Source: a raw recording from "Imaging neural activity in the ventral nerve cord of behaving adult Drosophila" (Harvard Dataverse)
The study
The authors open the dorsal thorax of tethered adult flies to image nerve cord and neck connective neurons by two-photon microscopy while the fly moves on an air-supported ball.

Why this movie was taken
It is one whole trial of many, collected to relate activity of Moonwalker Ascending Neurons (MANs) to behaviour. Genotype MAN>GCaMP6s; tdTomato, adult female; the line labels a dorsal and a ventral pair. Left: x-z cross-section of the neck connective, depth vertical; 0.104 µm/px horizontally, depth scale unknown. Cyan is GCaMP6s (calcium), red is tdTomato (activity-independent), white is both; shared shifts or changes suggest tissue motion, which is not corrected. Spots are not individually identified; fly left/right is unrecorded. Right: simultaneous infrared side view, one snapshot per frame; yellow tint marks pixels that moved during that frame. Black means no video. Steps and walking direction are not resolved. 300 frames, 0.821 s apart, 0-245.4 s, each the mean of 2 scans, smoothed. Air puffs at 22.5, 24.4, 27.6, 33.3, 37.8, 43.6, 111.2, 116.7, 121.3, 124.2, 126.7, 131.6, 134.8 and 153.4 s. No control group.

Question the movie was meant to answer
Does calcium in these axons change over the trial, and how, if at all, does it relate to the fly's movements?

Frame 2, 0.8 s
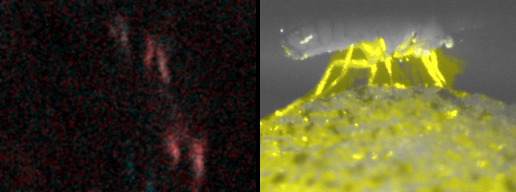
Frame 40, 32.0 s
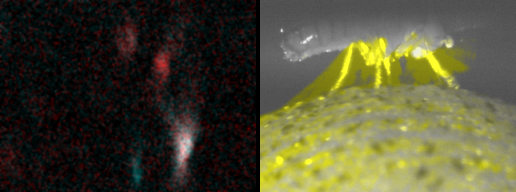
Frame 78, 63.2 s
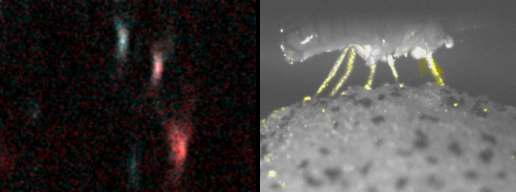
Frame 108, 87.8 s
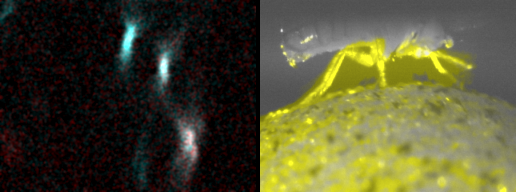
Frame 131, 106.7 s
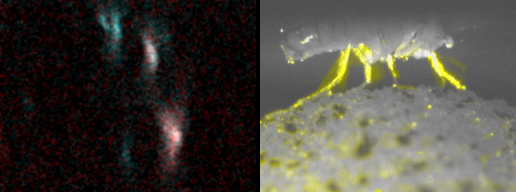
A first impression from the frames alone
Shallow moonwalker pair fires around an abdomen-moving act, not around walking or stopping. Frames: both shallow fibres turn GCaMP6s-rich with abdomen-tip movement and a slow or slowing ball (6.6, 87.8, 106.7, 160.0, 202.7, 238.0 s). They stay mostly tdTomato through vigorous bouts (32.0, 55.8, 125.6, 128.9, 182.2 s) and in long stillness (41.9, 146.9, 174.8 s). The notes count 13 of 14 abdomen episodes with a clear or further rise. Knowledge: artificial activation of this line drives backward walking, and other recordings report coding of pushing. Inference: the fibres send the brain a discrete event such as a push, brace or start of backward stepping. The abdomen link is not in the background and may be an accompaniment, since the notes say another fly shows it weakly.

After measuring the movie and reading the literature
Fly's "moonwalker" nerve fibres fire with abdomen movements
In two tethered flies, a pair of nerve fibres that carry signals up to the brain tended to become active as the abdomen tip drew toward the head, probably as part of an already known pushing act; what causes the link was not tested.

What is not tested comes first. These files cannot show cause: the abdomen was never held or moved, stepping is unresolved at 0.82 s, and two flies were seen. What they show is a coincidence.

In fly 2 it is strong. Among all side-view pixels, movement at the abdomen tip best predicts the calcium drive of the shallow pair, r=0.80 and 0.84 in two trials, null maxima about 0.35. With the mask chosen in one trial and tested in the other, 11/11 and 13/13 abdomen episodes were followed by a rise (chance about 0.35). With a lower threshold it is 14/18 and 14/16, and 23 of 27 rises had abdomen movement. Walking with the abdomen still went with falling calcium.

In fly 5 the same tint measure failed. A second, post hoc measure succeeded: the tip shifts headward with calcium, r=0.63 and 0.59, as in fly 2 (0.63, 0.51). Headward jumps came with 10/16 and 8/11 calcium events (null 0.40, 0.30), and 21/24 and 12/14 tip jumps were followed by rises; a stage speck showed no such jumps in any of four trials. The 10/16 result is only just beyond chance. In fly 2 the mid-abdomen moves too, and the stage speck's step size follows the drive (0.46, 0.27), so a passive shift with slight shaking is possible there. Vertical motion differs in sign between flies.

"Not around walking" is too strong. No abdomen episode had a still ball, and leg and ball images alone predict the drive across trials (r=0.50-0.69). They do better than tip displacement in all four trials, although the tip adds to them. The abdomen mask beats them in fly 2 only, perhaps because leg and ball tint saturate.

The source paper reports that dorsal moonwalker events accompany six-leg pushing, and a later screen confirms push coding. The simplest account is that the abdomen retracts, actively or passively, in that push.

Could processing have made this? Averaging two scans and smoothing blur timing but act alike on red and green. Display clipping flattens green peaks (37 and 35 frames) and cannot create rises. Yellow tint does contaminate a loose tip box with leg smear, which the mask reduces, and the fly 5 tip box was almost free of tint. Shared red-green change (0.48-0.71) shows some tissue motion, too small to explain the green swings.

What remains new is the link with abdomen movement, not found in the passages opened. Full-rate video of these trials, scoring pushes and retractions separately, would decide it.

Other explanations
1) dMANs report abdominal movement itself (about 15%). For: in fly 2 the abdomen mask outdoes a leg/ball image model (partial r 0.57-0.73 against 0.17-0.24), and in all 4 trials tip shift adds to legs/ball (partial r 0.28-0.36 for drive). Against: leg and ball tint saturate, which handicaps that model; with tip displacement as the measure, legs/ball predict drive better than the tip in all 4 trials (0.58-0.63 against 0.44-0.53); no episode with a still ball.
2) Passive displacement by leg force or body pressure: not separable here, included in the best explanation. In fly 2 the whole abdomen shifts, which fits it.
3) Optical artefact, tissue motion or brightness (under 5%). Against: green changes far more than red and decays slowly after the movement. For: red-green correlation 0.48-0.71; the deep profiles also follow the tip weakly in fly 2 (up to 0.32).
4) General arousal or walking (under 5%). Against: ratio falls on average while walking with the abdomen still. For: ball motion correlates weakly with drive, 0.16-0.27.
5) Air puffs (under 3%): 11 of 14 without a rise; 1757 had two puffs and 13 episodes.

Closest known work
Nearest: PMC6197219 (opened): same recordings and neurons; dMAN events with six-leg pushing. New here: only the coincidence with abdomen movement.
PMC10076225 (opened; passages and part of Methods): MANs encode pushing and backward walking, weaker forward walking; legs and abdomen were tracked. No abdomen-movement encoding by MANs found; its supplementary per-line data were not seen.
PMC6828327 (opened; passages): abdomen angles tracked in tethered flies, optogenetic MDN activation; no MAN imaging found.
PMC7710706 (opened; passages): MDN targets; abdomen points tracked; no such link found.
PMC12222017 (opened; passages): ascending-neuron connectome; nothing on dMAN and abdomen found.

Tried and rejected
Wide-box tip tint (r 0.52-0.67; contaminated by the hind leg), replaced by a mask from the other trial. Tint as an abdomen measure in fly 5: failed. Half-pixel vertical shift: too coarse. Vertical displacement as the shared feature: opposite sign between flies. First 1810 vertical-shift result: affected by an early bright object at the tip. Mid-abdomen glint as a still control: rejected in fly 2, where it moves with the events. Ball-blur anisotropy, ball starts and stops: weak or inconsistent. Low abdomen threshold: 14/18 and 14/16.

